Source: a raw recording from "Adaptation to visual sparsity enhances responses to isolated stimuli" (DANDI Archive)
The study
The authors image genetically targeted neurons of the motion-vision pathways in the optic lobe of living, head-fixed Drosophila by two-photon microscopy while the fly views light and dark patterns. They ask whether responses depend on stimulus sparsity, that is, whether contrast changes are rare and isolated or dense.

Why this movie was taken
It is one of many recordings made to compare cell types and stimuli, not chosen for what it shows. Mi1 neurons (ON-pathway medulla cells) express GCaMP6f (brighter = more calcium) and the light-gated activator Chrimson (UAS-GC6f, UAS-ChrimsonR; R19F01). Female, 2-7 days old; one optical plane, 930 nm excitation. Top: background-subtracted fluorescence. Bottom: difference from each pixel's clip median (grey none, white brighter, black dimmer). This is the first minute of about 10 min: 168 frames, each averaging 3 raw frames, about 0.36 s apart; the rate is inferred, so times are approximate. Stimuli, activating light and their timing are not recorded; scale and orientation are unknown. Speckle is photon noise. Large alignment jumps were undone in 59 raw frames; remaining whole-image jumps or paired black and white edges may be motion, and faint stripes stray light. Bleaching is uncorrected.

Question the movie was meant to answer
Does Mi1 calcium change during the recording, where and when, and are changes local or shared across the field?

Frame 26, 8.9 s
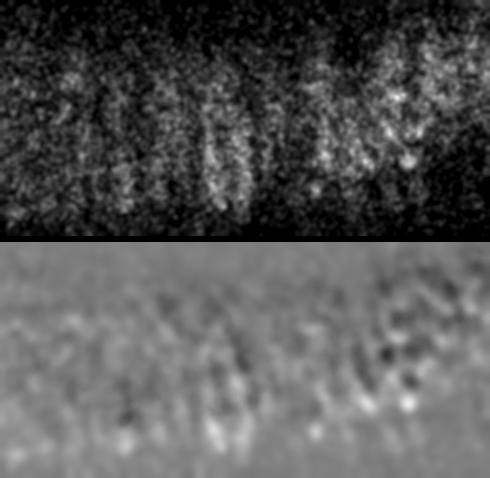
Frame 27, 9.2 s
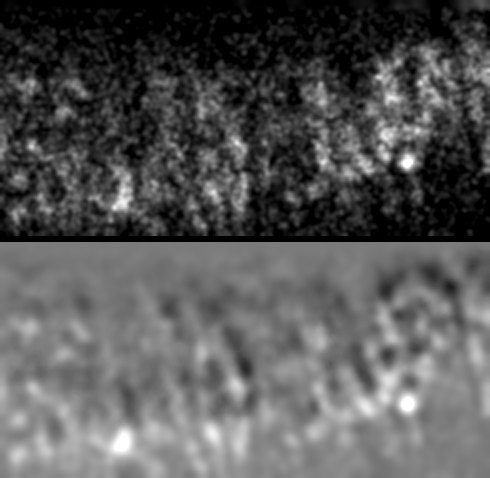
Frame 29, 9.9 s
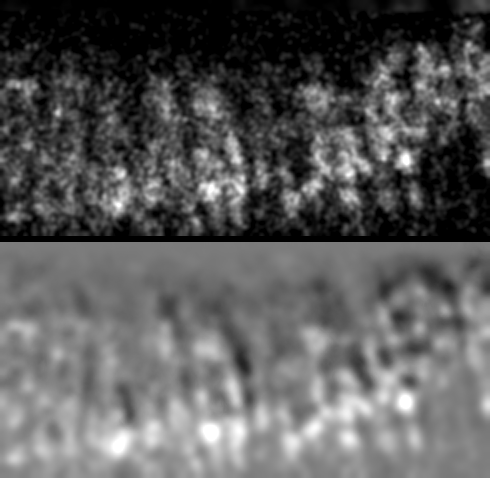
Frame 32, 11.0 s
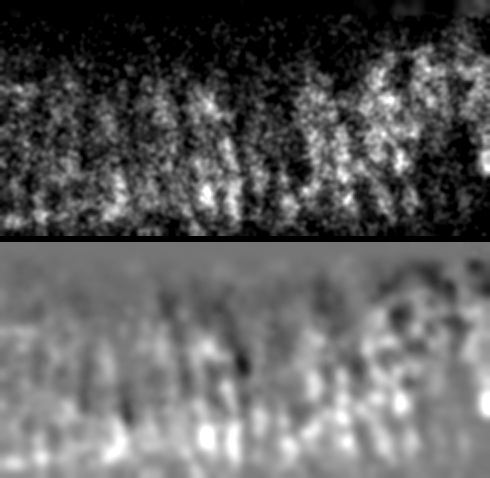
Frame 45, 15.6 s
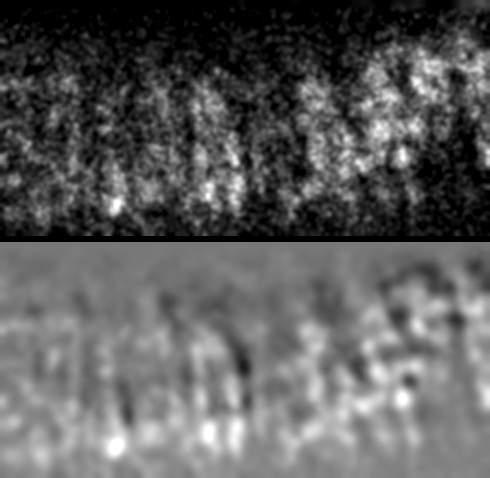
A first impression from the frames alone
Mi1 calcium stops falling between light pulses and holds a raised plateau for about 24 s. Seen: troughs of about a quarter to a third of median between pulses give way to a sustained level about 20-50% above median, which survives the return to usual position at 16.0 s and exceeds the earlier pulse peaks. Stray-light steps near 10.6, 12.4 and 14.6 s suggest the 2 s pulses went on, so input timing probably did not change but the cell's return to low calcium did. Known: dimming should restore L1 glutamatergic inhibition, and Mi1 normally signals contrast changes. Inference: tonic Chrimson drive, a state or neuromodulator change, or loss of effective OFF inhibition could produce this. GCaMP6f saturation could hide peaks but would not by itself remove the troughs.

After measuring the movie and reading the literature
Fly visual neurons stuck high after brain shift
In one fly, at about the time the image of the brain jumped, calcium in the imaged Mi1 visual neurons rose and nearly stopped fluctuating for about 25 seconds, staying high for 17 seconds after the image jumped back, for a reason the recording cannot settle.

The cause of this event cannot be tested here: there is no light log, stimulus log or fly video, and no other Chrimson fly was imaged in this minute. It is one event in one fly.

Mi1 cells pass brightening signals to the ON motion pathway. In this fly they first follow full-field flashes, between 0.83-0.92 of the clip median at peaks and 0.25-0.38 in troughs. After the third flash calcium falls only to 0.60, then climbs as the image jumps 12-17 pixels at 8.9 s. Whether calcium or movement came first is unresolved within about two averaged frames. It stays up when the image returns at 16.0 s (1.37-1.45), sags to about 1.23, and falls at 33.4-34.8 s in 10 of 10 field bins. The observation holds.

Before 16 s the absolute level is uncertain, because the displaced tissue is another plane or deformed (r=0.87). After 16 s the plane is nearly, not perfectly, the same (r=0.965 against 0.99 expected). Detector gain is unchanged and pixels are not saturated.

Flash modulation falls in 10 of 10 bins during the displacement, and an injected flash signal is recovered. Peaks vanish with troughs, which argues against a selective loss of OFF inhibition and for cells held high at about 1.6 times the flash peak.

Movie 736, without Chrimson and at the same recording time, changes the reading. It has seven flashes ending near 16.5 s, a low flat period to 23.5 s, then strong responses. If 926 had the same schedule, no dark pulses remained after 16.5 s, so 'stops falling between pulses' describes only 8.5-16 s. The later anomaly is then a level 2.0-4.6 times pre-flash, where 736 is 0.8-1.3 times, and a 1.1-1.2-fold range where 736 spans 9-15-fold. The shared schedule is inferred: 736 and 750 match well (r=0.90), but 926 matches less well, at r=0.56 with 750 and not significantly with 736, where one wrong lag fitted better.

Inference: a strong shared depolarisation triggered by a disturbance of the animal or preparation (about 40%). Unlogged Chrimson drive is the main rival (about 25%). Potassium surges in stressed fly brains and opsin crosstalk are known but not shown here.

The nearest opened paper describes Mi1 plateaus only during light. The source paper could not be read. I found no report of such an event, but an accident of a settling preparation is quite likely. Light logs, fly video and the other nine minutes would decide.

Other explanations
1. Tonic Chrimson drive by an unlogged light, about 25%. FOR: fly carries Chrimson; flat, shared, quickly ending. AGAINST: no clear added background (photon-transfer intercept scales with tissue brightness; weak, since filtered light would not show); coincidence with the jump would be chance. The 930 nm scan is on throughout, so alone it cannot time the event.
2. Uncontrolled steady light on the eye (displaced shielding or screen), about 10%. Could raise Mi1 and mask contrast; not testable.
3. Optical cause of the post-16 s level (small axial shift, clearing, laser power), about 12%. FOR: r=0.965 is below the same-plane expectation; plateau/peak is nearly uniform (1.47-1.71). AGAINST: detector gain constant; scaling cannot remove flash modulation, although that loss is measured only while displaced.
4. Scheduled stimulus difference in 926, about 8%. FOR: its clock match is the weakest. AGAINST: 736 stays low at 17-23 s; 736 and 750 agree across genotypes later.
5. Selective loss of L1/OFF or C2 inhibition (the first reader's idea), about 5%. AGAINST: peaks vanish too, and dark pulses probably ended by 16.5 s.
Indicator saturation could add flatness, but 736 and 750 reach about 10-13x their troughs against 5-6x here; baseline calcium is unknown.

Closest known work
Nearest opened: PMC13211874 (passages read): Mi1 GCaMP6f responses to full-field flashes are transient then sustained and return to baseline at light off; silencing C2 enlarges and slows them. Same cell and indicator; its plateau lasts only during light and is altered genetically, with no movement event. Left as new here: a level above flash peaks for about 25 s, beginning near an image jump and outlasting it, seen once.
PMC6079023 (passages read): states Mi1 depolarises to light increments; L1 Chrimson activation under 920 nm imaging lowers Mi1 calcium. No raised plateau in the passages read.
PMC9651947 (passages read): walking suppresses small-object visual projection neurons and cites Strother 2018 on behavioural modulation (that paper not opened). Different cells; gain loss, not a raised level.
PMC12831606 (passages read): 920 nm imaging weakly drives or desensitises a red-shifted opsin in mouse cortex. Crosstalk only.
PMC3236231 (passages read): potassium surges resembling spreading depolarisation in the fly brain under anoxia or ouabain. Possible mechanism; not Mi1, not movement.
PMC3411070, PMC4443275: not opened, listings only; octopamine modulation of fly motion-sensitive neurons.

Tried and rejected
Could the processing have produced it? Averaging 3 raw frames blurs the onset order (frames 24-26) but cannot make a 24 s level. Undoing alignment jumps in 59 raw frames (about 20 averaged frames, matching frames 26-45; inference) may set how large the displacement looks, not the level after frame 46. Per-frame background subtraction could hide a steady stray light. A single plane leaves axial change partly open. The one-minute excerpt hides whether it recurs in the other nine minutes.
Rejected: axial shift as sole cause, detector gain change, display saturation. Dark-corner noise as a light meter: unusable, arbors enter the corner. Row-stripe signal: no clear flash timing. Background-offset steps at frames 31, 36, 42 fit continuing flashes but are weak. In the displaced epoch the largest of the tested periods is 6.5 frames, not the flash period 5.7. The 842 elevation as a repeat: rejected. Late-movie clock: 929/801 r=0.04, 801/842 r=-0.09, so those do not support a shared schedule.

